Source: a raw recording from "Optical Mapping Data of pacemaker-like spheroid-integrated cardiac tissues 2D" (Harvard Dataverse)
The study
Engineered neonatal rat ventricular cardiomyocyte tissues (the "sink") are joined to pacemaker-like spheroids (the "source"). Four 2D recordings each pair a different source and sink; wild-type/wild-type is the control. A related dataset holds 3D tissues.

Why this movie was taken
It is the recording of the HCN4 source with wild-type sink, one of the four pairings, not selected for what it shows. Two rectangular sheets lie one above the other, each with a neck and round pad at right; the pad is inferred, not labelled, to be the spheroid site. The archive gives one condition for the whole field. Left panel: raw fluorescence (gamma 0.8). Right panel: dF/F of the same field, black 0 to white 0.22; brighter means higher calcium. Indicator and pixel size are unknown. The excerpt covers 15 to 27 s of a 30 s, 200 Hz recording: 600 frames, 20 ms apart, each averaging 4 camera frames. No stimulus is recorded (inferred unpaced). dF/F is smoothed and uses a running 3 s baseline, so slow changes are suppressed. There is no motion correction, so movement can alter edges; glow outside the tissue is probably scattered light.

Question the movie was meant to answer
Does calcium change in each sheet and its pad without recorded pacing and, if so, where, when and how regularly?

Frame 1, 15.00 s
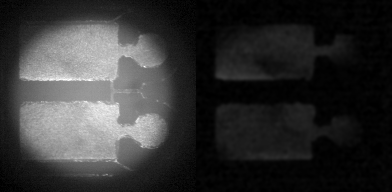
Two sheets of neonatal rat ventricular cardiomyocytes lie side by side, each narrowing through a neck into a round pad, where the HCN4 pacemaker-like spheroid probably sits. In cardiac muscle generally, HCN4 carries an inward current that pulls the membrane toward threshold between beats. The source must then deliver enough current through gap junctions to fire the much larger wild-type sink, and the neck is where that source-sink mismatch should matter most. Each action potential opens L-type calcium channels, the sarcoplasmic reticulum releases more calcium, and SERCA and the sodium-calcium exchanger clear it, so the indicator reports excitation indirectly, as a quick rise and slower decay. Without recorded pacing, the movie can show whether each tissue beats, where activation begins and how regular it is.

Both tissues now hold calcium near the low end of the range, with no sharp wavefront in sheets, necks or pads. The lower tissue is nearly uniform, which suggests rest or late recovery. The upper sheet is less even: calcium is slightly higher along the edge facing its neighbour, away from the neck, and lower in a patch nearer the neck. That could be uneven recovery from an earlier beat, early activation, or edge movement; one frame cannot decide.

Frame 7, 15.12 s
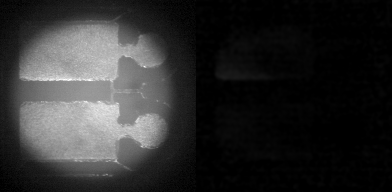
Both tissues are clearing calcium after an earlier beat, which the cells probably do by returning it to the sarcoplasmic reticulum through SERCA and extruding the rest through the sodium-calcium exchanger. The signal falls steadily over 120 ms with no new upstroke, so the lower tissue was still recovering at 15.00 s rather than at rest. It now sits at the bottom of the displayed range.

Recovery is uneven. Both pads, already low, fade out by about 15.10 s, before their sheets. The upper sheet keeps a weak residue longest along the edge facing its neighbour, farthest from its neck. That strip dims in place without spreading, which argues against early activation. The cells there may have fired later, cleared calcium more slowly or released more, though edge movement could contribute. Pads recovering first would fit activation from pad to sheet, but their lower signal could explain it too, and the upstroke was not seen. The two tissues decline nearly together, so their last beats may have been close in time.

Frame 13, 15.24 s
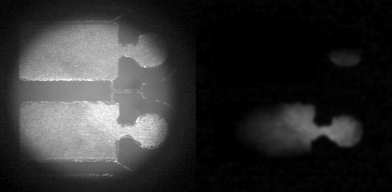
The lower tissue fires spontaneously from its pad and drives its sheet. Calcium first rises at about 15.18 s along the pad margin farthest from the neighbouring tissue. It then fills the pad, and by 15.22 s has crossed the neck and entered the sheet; at 15.24 s it fans out over more than half of it, still weaker at the leading side. Such spread fits action potentials passing through gap junctions, each cell then releasing its own stored calcium. The neck causes no obvious hold-up, so the source is apparently supplying enough current for this sink, though smoothing could hide a short delay.

The upper pad starts about 40 ms later, at its margin facing the lower tissue, and its neck and sheet remain quiet. The close timing could be coincidence or some coupling between the tissues; one beat cannot tell. Pad-first activation supports the earlier reading of pad-first recovery, but does not show that HCN4 is the cause.

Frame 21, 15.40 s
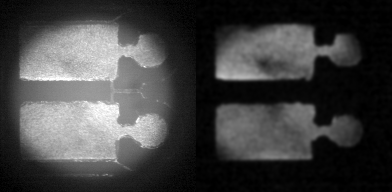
The upper tissue completes the same pad-to-sheet sequence as the lower one, and both then begin clearing calcium. At 15.26 s the upper pad is active and calcium is just fanning out from its neck, while the lower sheet is already active to its far end. By 15.30 s the upper sheet is active throughout, though weaker at the end farthest from its neck. The upper sheet was therefore driven through its own neck, not across the gap from the neighbouring sheet; coupling between the pads remains possible.

Decline begins in the pads and lower tissue by 15.40 s, fitting first-on, first-off recovery. The upper sheet's facing edge, far from its neck, keeps brightening until about 15.34 to 15.38 s and stays high. This supports late activation or larger release as the reason for its earlier residue, although contraction shifting the edge could exaggerate it. A nearby patch stays dim throughout: its cells are engulfed by the wave but probably release less calcium, or movement masks their signal.

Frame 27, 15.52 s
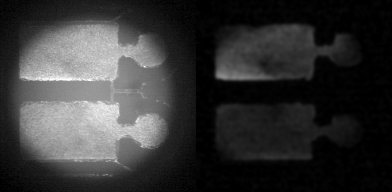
Both tissues are now in the clearance phase of the same beat, and neither pad starts another. The cells are presumably pumping calcium back into the sarcoplasmic reticulum and extruding the rest. The lower tissue loses well over half its signal in 120 ms and becomes nearly uniform, while the upper sheet falls by roughly half. The upper sheet reaches the lower one's level some 60 ms later early in the decline and about 100 ms later near its end, yet it fired only 30 to 40 ms later. Later activation therefore explains only part of the lag: the upper tissue also holds calcium longer, staying above half its peak for about 235 ms against about 215 ms below. Slower clearance or a longer release would do this.

Within each tissue, the pad stays below its sheet throughout. The upper sheet's facing edge, far from the neck, again holds calcium longest, as in the previous beat's residue, so this is a repeated regional property rather than a one-off event, though repeated contraction could also produce it. The nearby dim patch fades along with its surroundings and shows no delayed rise, which favours weak release or masking by movement over late firing.

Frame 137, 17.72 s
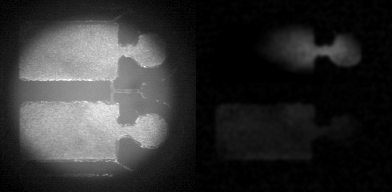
The two tissues are now beating out of step, each apparently set by its own pacemaker site. At 17.26 s the upper tissue is fully active while the lower has almost finished clearing. The lower sheet then fires by 17.40 s, with its pad and neck leading, and at 17.72 s the upper wave fans out from its neck while the lower tissue is recovering again. The near-synchrony around 15.2 s was therefore probably coincidental, and strong coupling between the pads now looks unlikely, though weak coupling remains possible.

Matching wave positions to the earlier beat, and assuming four cycles elapsed in each, gives about 0.54 s per beat below and 0.61 s above, so a slightly faster lower source would explain the drift. Both necks still conduct. The upper sheet's bright facing edge and dim patch recur while its neighbour is quiet, which points to properties of that sheet, or its own contraction, rather than scattered light from the lower tissue.

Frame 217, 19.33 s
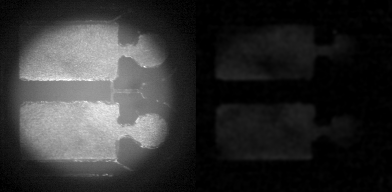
The two tissues have drifted back into near-alignment, but with their order reversed, which is what independent pacemaker sites running at different rates would produce. Both are almost quiet at 18.87 s. At 18.93 s the upper pad is active and its wave is just leaving the neck while the lower tissue is silent. The lower wave reaches mid-sheet only at 19.01 s, when the upper sheet is already fully active. The timing fits about seven lower beats to six upper beats since 15.2 s, keeping each rhythm near 0.54 and 0.61 s. Neither tissue visibly captures the other, so coupling between them now looks weaker still.

Although it fires first, the upper sheet has cleared only to about the lower one's level by 19.33 s. Its earlier lag therefore was not just late activation; slower clearance probably contributes. Its bright facing edge and dim patch recur with the firing order reversed, supporting a fixed regional property or repeated contraction.

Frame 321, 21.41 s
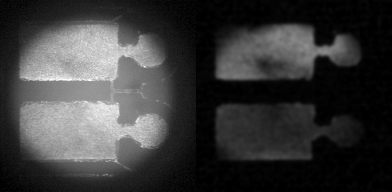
Both pacemaker sites are keeping their own steady rhythm. The lower wave enters its sheet at 21.15 s and the upper pad and neck fire at 21.35 s, the times expected after about eleven lower and ten upper beats since 15.2 s at 0.54 and 0.61 s each. The upper tissue does not fire early although its neighbour is active and its own calcium has returned to baseline by 21.29 s, so any coupling is too weak to reset it. If both pads carry the same HCN4 source, as the single condition suggests, local differences in source strength or load probably set the two rates.

Both necks still conduct, and the upper sheet is active throughout within 60 ms. Its facing edge is again brightest late in the beat and last to clear, just before the pad refires. The lower sheet also has a weaker zone near its facing edge, so the earlier description of it as nearly uniform holds only late in recovery.

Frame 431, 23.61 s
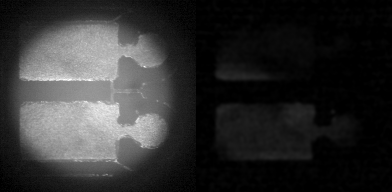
The pacemaker sites have kept their separate rates, and each still drives its own sheet on every beat shown. The upper pad starts at 23.15 s and the lower wave leaves its neck at 23.29 s, close to thirteen upper and fifteen lower beats since 15.2 s at 0.61 and 0.54 s. The upper pad again lights first along its margin facing the lower tissue, which suggests a fixed leading site. The lower tissue stays silent at 23.21 s beside a fully active neighbour, then fires on its own schedule.

The upper sheet's facing edge fires late: at 23.19 s the middle of the sheet is strongly active while the edge far from the neck is still dark, and it joins in by 23.21 s. It then rises well above its surroundings by about 23.27 s and holds there to about 23.35 s. A delay of some 20 to 25 ms followed by a larger release fits best; the tissue edge moves too little for contraction to be the main cause. The lower sheet also pairs a bright corner near its neck with an adjoining dim patch. By 23.61 s both are mostly cleared, the upper edge last.

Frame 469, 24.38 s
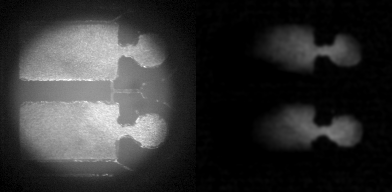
Both pacemaker sites fire almost together again at the end of this interval because their separate rates have brought them back into phase. The upper tissue leads by roughly 60 ms at 23.85 s: it is active throughout while the lower wave is still crossing its sheet. At 24.32 s a trace of calcium appears at the upper pad's usual leading margin, and by 24.38 s both waves have crossed their necks to similar distances. Losing that lead in one beat fits the period difference, with about 15 upper and 17 lower beats since 15.2 s, so alignment alone does not indicate coupling.

Away from its facing edge, the upper sheet falls below the lower one by 24.06 s, as expected from its head start. That lead shrinks during recovery, however, to about 40 ms in mid-decline and 20 ms near the end, so the upper tissue as a whole holds calcium longer, not just its facing strip, which is still lit at 24.26 s. The new upper wave reaches farther along the opposite side than along this edge, as expected if the edge is activated late, and the delay recurs beyond the dim patch.

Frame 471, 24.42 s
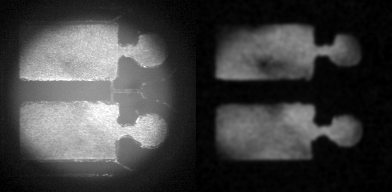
Both waves finish crossing their sheets almost together, each driven from its own neck, with no second firing site visible. By 24.40 s calcium has risen weakly to the far ends, and by 24.42 s both sheets are strongly active while the pads change little, having fired first. This fits gap-junction current triggering release cell by cell, although averaging and smoothing prevent a reliable conduction speed.

The upper sheet's facing edge away from the neck lags the sheet's middle at 24.40 s, then becomes one of its brightest regions by 24.42 s. Its activation delay therefore recurs, followed by a large rise; delay alone would not explain the height. The neighbouring dim patch stays low as cells all around it rise, so it is not just awaiting the wave. The lower sheet's bright corner and dim patch also appear during the upstroke. Contraction usually lags calcium, so this early pattern modestly favours local differences in release, but does not exclude movement.

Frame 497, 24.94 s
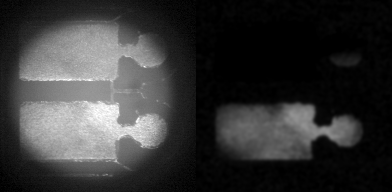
After starting almost together, the two pacemaker sites separate within one beat. Calcium reappears in the lower pad at 24.86 s, along its margin farthest from the upper tissue, and by 24.94 s the lower wave has crossed its neck and sheet. Only then does the upper pad light up, at its usual leading margin, with its neck and sheet still quiet. This returns about 0.6 s after the trace at 24.32 s, while the lower sheet nearly repeats its 24.42 s state in just over 0.5 s, directly supporting the two inferred periods. Near-simultaneous firing did not lock the sites together, so independent rhythms remain the best reading.

The shared start also allows a fair comparison of recovery. At 24.76 s the upper sheet, neck and pad all retain slightly more calcium than the lower tissue's. The running baseline could produce so small a difference, but it agrees with the longer upper transients of earlier beats. The facing strip is still the last to clear, faintly visible at 24.86 s.

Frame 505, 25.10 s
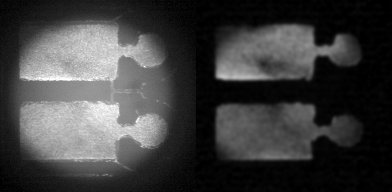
The upper pad drives its own sheet while the lower tissue turns to clearing calcium, so the beats are now offset by roughly the difference between the two periods. From the upper pad's leading margin at 24.94 s, activity crosses the neck and just enters the sheet by 24.96 s. At 25.00 s it covers most of the sheet, weakest at the far end, and by 25.02 s the far end has risen too. The neck again shows no obvious hold-up, suggesting ample source current. The slower step is the pad itself: the wave takes about as long to cross it, some 35 to 40 ms, as to cross the sheet, which is about three times longer. Weaker coupling or excitability in the pad could do this.

The lower tissue declines from about 25.02 s, its pad staying lowest. Its bright corner near the neck has fallen much of the way by 25.10 s but still exceeds the rest of the sheet: it fires a little early, peaks higher and decays with the same half-width, as a larger release would. The upper facing strip lags at 25.00 s, then climbs until about 25.04 to 25.08 s, reaching well above the sheet's middle. Scaled to its own peak, this rise resembles that of the neighbouring far end, so late activation with a larger release is enough to explain it.

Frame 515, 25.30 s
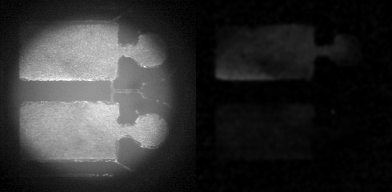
Both tissues are relaxing: their cells are presumably returning calcium to the stores and extruding the rest, and neither pad starts another beat. The lower tissue is almost at the bottom of the displayed range by 25.30 s, with its pad no longer distinguishable, while the upper pad and sheet still hold a little calcium. The upper sheet reaches a given low level roughly 100 ms after the lower one although it fired only 60 to 70 ms later, so later firing explains most of the difference and a longer calcium transient the rest. The lower pad's silence is expected, since at 0.54 s per beat it is next due near 25.40 s.

The lower sheet's corner near the neck stays faintly above its surroundings until about 25.26 s. Cells that fire early yet remain brightest late suggest greater release or slower late removal there, or tissue movement. The upper facing strip again clears last.

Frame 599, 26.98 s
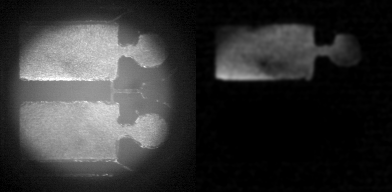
The two pacemaker sites have drifted to almost opposite phases, so each sheet now fires while the other recovers. A trace of calcium appears at 26.46 s along the lower pad's usual leading margin, and by 26.52 s its wave has crossed the neck into the sheet. The upper pad first shows a trace near 26.72 s, and its wave is fanning out by 26.78 s. Those times fit three further beats in each tissue at the known periods. The lead of roughly 0.06 s near 24.9 s has therefore grown to about 0.26 s, as steady, uncoupled rhythms would produce.

The upper tissue is probably excitable again when the lower one fires, yet it stays quiet until its own time, further evidence against strong coupling.

The regional patterns also recur. The lower corner near the neck stays above its surroundings from upstroke into late recovery. The upper facing strip lags at 26.78 s, and by 26.98 s remains brightest while the sheet's centre declines. Its time above half-peak is nearly that of the neighbouring far end, so late activation and a larger release explain most of its persistence; somewhat slower late clearance or a contribution from contraction remains possible.

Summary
Each cardiac tissue behaves as a self-beating unit in which a site in the pad fires first and drives its sheet through the neck. Gap-junction current probably carries excitation, and each cell then releases and clears its own calcium. The lower pad led at about 15.18 s and the upper about 40 ms later, but by 17.26 to 17.72 s they were out of step. They realigned in reversed order near 18.93 s, fired almost together at 24.32 to 24.42 s, separated by 24.94 s and were nearly opposite by 26.46 to 26.78 s. This drift fits mean periods of 0.537 s below (22 upstrokes) and 0.606 s above (20 upstrokes), without visible coupling. Every beat conducted one-to-one from pad to sheet, with no dropped beat or alternation. The necks caused no hold-up; the slow step was the pad, where the wave took about as long, 35 to 40 ms, as in the roughly three times longer sheet. The upper tissue held calcium longer per beat, about 235 ms at half-peak against about 213 ms, and its facing strip cleared last.

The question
Yes: calcium cycles in both sheets and both pads without recorded pacing. It rises first in the pads (15.18 to 15.24 s, 24.86 to 24.96 s), crosses the necks and fills the sheets, in that order on every beat. Both rhythms are regular: lower intervals span 0.534 to 0.541 s, and upper ones shorten slightly, from about 0.615 to 0.60 s. This recording alone does not show that HCN4 drives the rhythm: the pad's identity is inferred, and calcium reports excitation only indirectly. The wild-type/wild-type recording of the same length is much slower (four beats in one tissue, one in the other), and its three later beats in the more active tissue start in the sheet near the neck rather than in the pad. The HCN4/Kir recording shows no beat. Both fit an HCN4 source pacing an excitable sink, but each condition is one recording.

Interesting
The two tissues share one listed condition yet differ in period by about 13%, and neither rhythm is captured as the phase between them sweeps. Independence is very likely; differing source strength or load is a guess. Cutting each neck, measuring pad rates alone and repeating across samples would test it.

Each pad leads from an off-centre margin, on the same side in both tissues although one faces its neighbour and the other faces away, and conduction across the pad is slow. Slow calcium spread was also measured in TBX18 pacemaker spheroids, which have little Cx43 [PMC6864514]; whether coupling is low here is unknown. The shared side could reflect spheroid placement, seeding or a local temperature difference. Spheroid labelling, connexin staining, voltage mapping and rotating the dish would separate these.

The upper facing strip fires about 25 ms after mid-sheet, rises high and clears late on every beat, beside a persistently dim patch. Late activation plus a larger signal explains most of this, and edge movement looks too small to be the main cause; why the signal is larger (calcium handling or cell density) is open. Blebbistatin with ratiometric imaging, then SERCA and density staining, would help.

